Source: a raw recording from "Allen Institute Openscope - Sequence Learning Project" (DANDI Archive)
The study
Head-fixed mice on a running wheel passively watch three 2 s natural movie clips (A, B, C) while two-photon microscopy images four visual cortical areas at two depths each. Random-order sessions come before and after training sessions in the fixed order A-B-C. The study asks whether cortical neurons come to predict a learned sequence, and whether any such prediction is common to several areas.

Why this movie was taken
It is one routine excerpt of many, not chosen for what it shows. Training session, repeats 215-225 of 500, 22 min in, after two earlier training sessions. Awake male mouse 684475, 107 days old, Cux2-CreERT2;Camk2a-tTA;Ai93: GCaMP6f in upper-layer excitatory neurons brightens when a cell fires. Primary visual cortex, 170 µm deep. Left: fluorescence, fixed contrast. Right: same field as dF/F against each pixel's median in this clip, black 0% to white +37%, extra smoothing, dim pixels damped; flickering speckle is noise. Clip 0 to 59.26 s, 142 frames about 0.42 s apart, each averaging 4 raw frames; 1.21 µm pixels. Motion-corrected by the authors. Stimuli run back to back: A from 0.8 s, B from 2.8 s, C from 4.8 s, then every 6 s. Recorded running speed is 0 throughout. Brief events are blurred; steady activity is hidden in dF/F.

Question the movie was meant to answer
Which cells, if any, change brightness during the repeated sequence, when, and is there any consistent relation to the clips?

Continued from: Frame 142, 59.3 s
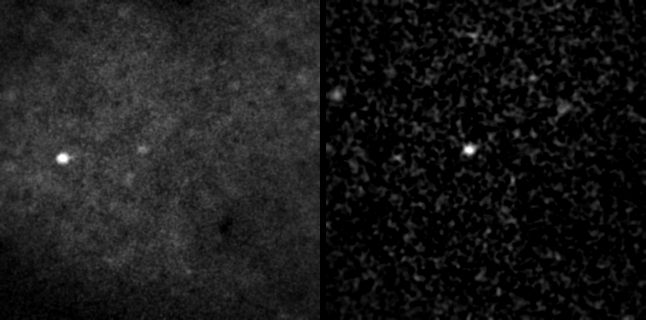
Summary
Layer 2/3 pyramidal neurons combine feedforward, local and feedback input and fire sparsely. Spikes admit calcium, which GCaMP6f reports as brief brightening. Here most cells stayed near baseline while small groups fired in turn, in the same order on most repeats.

- B-to-C change: a central neuron and an edge cell fired together at nine of ten changes (4.6, 10.5, 16.8, 28.6, 34.9, 40.8, 46.7, 53.0, 58.8 s), failing only near 22.8 s.
- Early C: one neuron fired 0.4 to 1.0 s into all nine full passes, weakly at 35.3 s, and was starting again at 59.3 s.
- Mid to late C: a ring-like cell fired 1.0 to 1.5 s into C (0.0, 5.9, 12.2, 18.1, 29.8, 42.0, 47.9, 54.2 s, weakly at 24.0 s), often with companions.
- A and B: responses were weaker or less reliable but repeated. A cell just below the very bright soma fired in six of ten B passes. A weak cell fired early in A in about eight of ten, and a corner neuron mainly in A.

Most bursts cleared within about a second.

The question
Largely answered for this field. Several cells brighten at fixed points in the sequence, most reliably around and within C, and more weakly in A and B. The B-to-C pair is raised in averages reaching only 0.1 s into C (10.5, 34.5 s), too early for C's first image to be a likely cause. In a random-order recording of the same field a day later (rec_16014978), the pair fired at the end of all nine B presentations, whether grey, A or B followed, and at none of four C onsets, none of which followed B. The end of B is therefore sufficient. It probably drives the pair directly, although an expectation of C evoked by B after training cannot be excluded. The early-C and ring-like cells fired in all four C presentations there, whatever came before, so C content drives them. Nothing here requires a prediction. Random-order sessions before training would settle the remaining doubt.

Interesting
1. Distant cells fire together. The B-to-C pair lies about 175 µm apart, yet fires together here and in random order. Their strengths do not clearly rise and fall together over these ten passes, so shared tuning to the end of B is a simpler explanation than strong linkage. I am confident they co-occur, but not why. Map their receptive fields and compare their correlations without stimuli.

2. C responses vary as a group. The early-C neuron, the ring-like cell and their companions weaken together near 35 to 36 s and are strong together near 30 s; their strengths are correlated across nine passes. The B-to-C pair does not follow them: it fires near 34.9 s and fails near 22.8 s, when early C is strong. A gain change limited to some cells, or eye position, could explain this. Layer 2/3 answers to repeated movies are known to keep their timing while gain varies, over weeks (PMC8397750). Test all 500 repeats against pupil size and gaze.

3. One soma stays very bright. It barely changes here while its neighbours flash. A day later it and its dendrites brighten strongly together for several seconds, so it is a living neuron that can still signal, not simply saturated with indicator. Its high resting level could be heavy expression or steady firing. Recording it electrically would decide.

